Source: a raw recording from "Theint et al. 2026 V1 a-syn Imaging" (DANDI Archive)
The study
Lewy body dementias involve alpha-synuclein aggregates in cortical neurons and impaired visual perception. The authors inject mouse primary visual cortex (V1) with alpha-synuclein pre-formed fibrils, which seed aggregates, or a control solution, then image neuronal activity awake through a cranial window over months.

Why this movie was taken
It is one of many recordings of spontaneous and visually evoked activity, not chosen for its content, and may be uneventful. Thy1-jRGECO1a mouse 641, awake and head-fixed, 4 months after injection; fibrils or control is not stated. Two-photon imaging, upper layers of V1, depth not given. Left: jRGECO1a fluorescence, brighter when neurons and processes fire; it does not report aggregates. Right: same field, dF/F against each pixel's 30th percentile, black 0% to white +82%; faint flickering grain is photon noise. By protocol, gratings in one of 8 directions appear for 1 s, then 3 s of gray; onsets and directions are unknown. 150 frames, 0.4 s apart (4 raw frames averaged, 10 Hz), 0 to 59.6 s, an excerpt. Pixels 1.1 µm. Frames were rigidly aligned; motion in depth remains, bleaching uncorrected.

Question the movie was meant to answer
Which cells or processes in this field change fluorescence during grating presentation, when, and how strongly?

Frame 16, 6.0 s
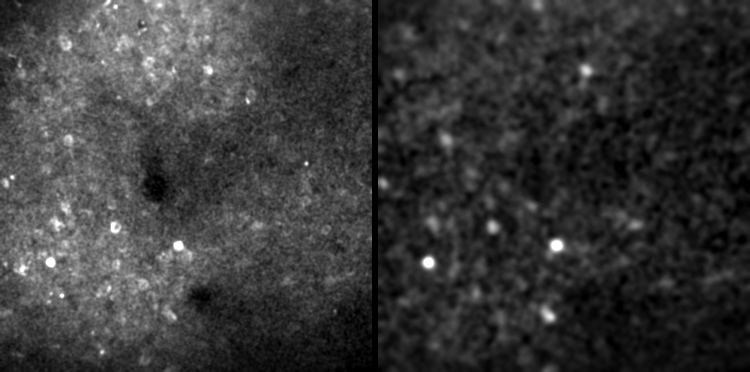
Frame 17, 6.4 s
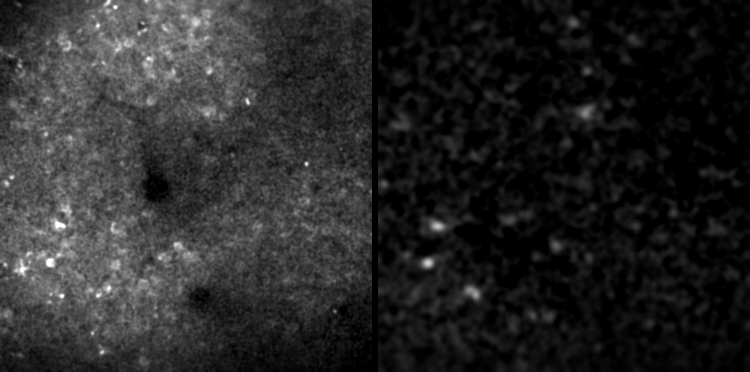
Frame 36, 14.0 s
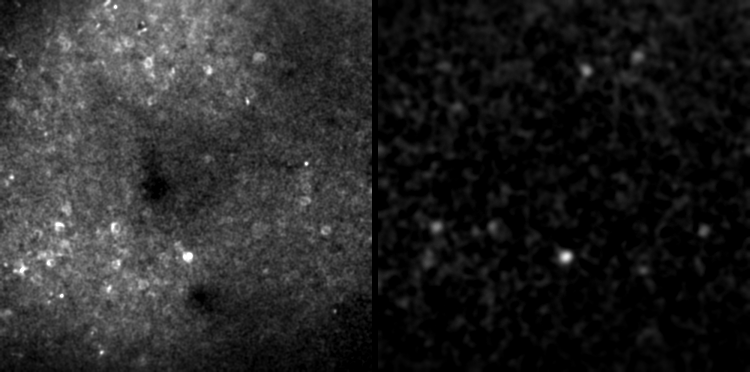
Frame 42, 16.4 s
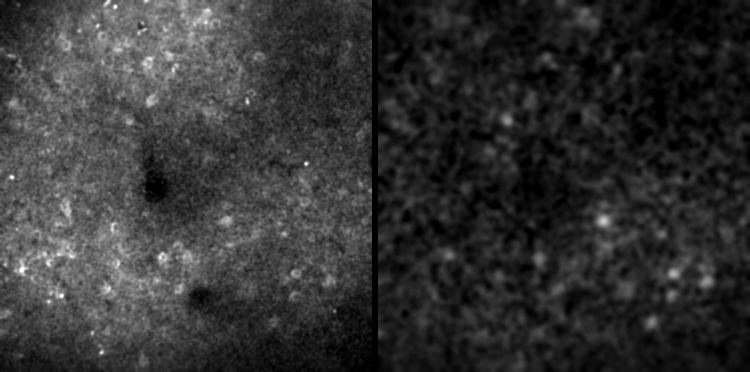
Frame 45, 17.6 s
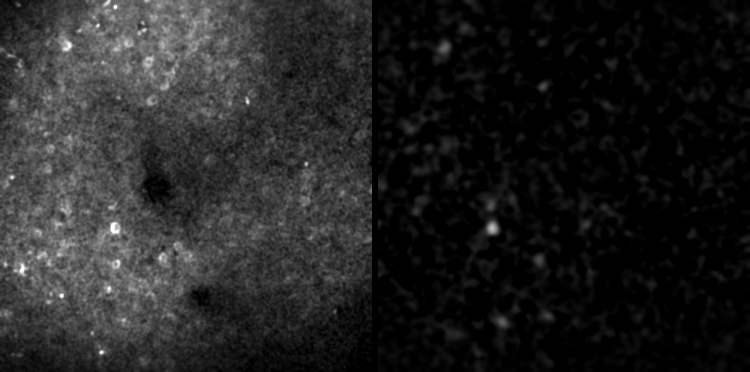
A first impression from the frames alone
The strong and weak trials fit a fixed direction order that steps about 135 degrees per trial. Seen: the far-side soma fires near 1.2, 13.2, 25.2, 33.2, 45.2 and 57.2 s, which are trials 0, 3 and 6 of an eight-trial cycle, then the same three again. A vessel-side ring and the ringed neuron share several of these trials. Weak trials (about 9.6-10.0, 29.2 and 41.2-42.0 s) are positions 2, 7 and 2. Inference: if each trial turns the grating by 135 degrees (either way), positions 0, 3 and 6 become adjacent directions (0, 45, 90), and positions 7 and 2 also become adjacent (225, 270). Responses would then vary smoothly around the circle, and the resemblance at three and five trials would come from neighbouring directions, not opposite ones as the summary proposed. In a 32 s cycle a lag of three is also a lag of minus five, so the 12 s and 20 s similarities are not independent evidence.

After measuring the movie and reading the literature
Neurons suggest a fixed, repeating grating order
In two of four mice watching moving gratings, which neurons fired suggests that eight gratings came in one fixed order repeating every 32 seconds, with stimuli three trials apart driving overlapping cells, as if the grating turned by about 135 degrees each time.

The stimulus log, which would decide this, is not available, and two of four grating movies do not show the order. Within those limits the first reader's idea holds up: the gratings seem to come in a fixed list of eight that steps three places around the stimulus circle, about 135 degrees if directions are 45 degrees apart.

In mouse 641 the far-side soma rises 64-157% on trials 0, 3 and 6 of both cycles and at most 36% in the response window of the other nine; a vessel-side ring does so more weakly. Both also fire between windows, so they are not purely stimulus-driven. Another ring answers nearly every trial, and the weak trials are not only positions 2 and 7.

Across 154 spots, activity best resembles that eight trials later, then three, five or eleven, and not one, two or four. As the reader noted, lags three and five are the same pairs in an eight-trial list. Of 2,520 circular orders, the proposed one ranks first in 641 and in 408, an animal the reader had not used; sequential order is near the bottom. It survives global regression and measures that ignore shared weak trials. Two spontaneous movies show neither repeat nor order.

The exact order is less secure than that rank suggests. It wins 57% of bootstraps in 641 and 77% in 408, though it is almost always in the top ten; close relatives win the rest. A simulation in which it was true put it first only 45% of the time. Without cell selection it ranks 7 and 2 at best. Mouse 698 repeats every 32 s without fixing the order, and 329 shows no repeat.

Of 48 cells strongly active in 641's first cycle, 38 were most active at the same or a neighbouring position in the second. In 408 it was 30 of 46, but mostly the same position; its neighbours alone (9 of 25) do not beat chance. Averaged held-out responses do show raised neighbours in both mice.

The opposite direction should lie four trials away, yet 641 shows no response there above right angles, and 408 an uncertain one. Superficial V1 is reported to be less direction-selective. Either these cells are unusually selective, or the stimuli span 180 degrees, or the list is irregular.

Averaging and indicator decay would link adjacent trials, not trials three apart. Direction tuning is the inferred cause; angles are unknown. The nearest paper opened used a fixed sequential order. What remains is a likely recovery of one laboratory's protocol, which could help re-analysis. It says nothing about alpha-synuclein. The source paper could not be read.

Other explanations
1. Sequential 45-degree order: predicts similarity at lags 1 and 7, which are among the lowest; rank 2,485 and 2,456 of 2,520. Under 1%.
2. Order redrawn each block: predicts no peak at 32 s. Against it in 641, 408 and 698; untested in 329, where no repeat was found in cells. About 2% for 641 and 408.
3. Fixed but irregular order: the bootstrap leaves room, with (0,2,7,4,1,5,6,3) winning 31% in 641 and (0,3,6,2,7,4,1,5) 15% in 408; the runners-up differ and only the 135-degree order wins in both. Positions 1 and 5 are weakly placed. About 12%.
4. Lag-3 pairs are opposite directions: a position has one opposite, yet 3 resembles both 0 and 6, and 7 resembles both 4 and 2; best opposite matching 0.19 and 0.16, repeat similarity 0.49 and 0.35. About 4%.
5. Circle spans 180 degrees (22.5-degree spacing, 67.5-degree step): fits the missing opposite peak in 641, conflicts with the stated eight directions. About 15%; this shares the three-place step.
6. Brightness, depth motion, shared weak trials: not removed by regression or lift, absent in spontaneous movies. Under 2%.
7. Processing. Four-frame averaging and slow indicator decay would link adjacent trials (lag 1), which are dissimilar. The 30th-percentile baseline and contrast are the same for all trials and cannot create a lag of three. Excerpting limits repeats and hides the sequence start, but cannot make the same pattern in a second animal. Under 1%.

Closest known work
Nearest: PMC9789112 (opened in part): eight directions 45 degrees apart, fixed order, mouse V1. Same: fixed list of eight. Differs: sequential 45-degree steps, stated by the authors. Left as new: only that this dataset's list appears to step by three places, read from activity.
PMC6448874 (opened in part): eight directions, 45-degree spacing; pseudo-random order unique to each experiment.
PMC7092962 (opened in part): direction modulation in the strongest cells 0.22 in superficial layer 2/3 to 0.53 in layer 4. A similar but not identical index here, if the order is right, is 0.73 (CI 0.57-0.88) in 641 and 0.56 (CI 0.38-0.75) in 408, from one or two trials each.
PMC9629826 (opened in part): random static gratings. PMC5519560 (opened in part): two directions, pseudo-random. PMC8643497 (opened, no match for grating or direction).
One search for inferring order from activity found nothing.

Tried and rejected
Whole-frame brightness: 4 s rhythm mixed with frame-wide dimming. Aligning mice: 641 and 408 match equally at rotations 0 (0.80) and 4 (0.83), so absolute position is not recovered. 698: three windows, several measures, reliable cells only; none ranks the order first; best 30, worst 2,272. 329 (85 um): 35 spots, no repeat; pixel blocks rank 100-2,038. Pixel-block order test without cell selection: 641 best rank 7, 408 best rank 2, 698 best 227, never first in any movie. Pixel-block lag profile: lag 3 exceeds lags 1, 2 and 4 in all four grating movies, but the margins in 408, 698 and 329 are small and untested. Field halves rank 1, 1, 6 and 11 in 641 and 1 to 2 in 408 (sets of four halves). Single cycles: rank 2, 2 (641) and 1, 2 (408).

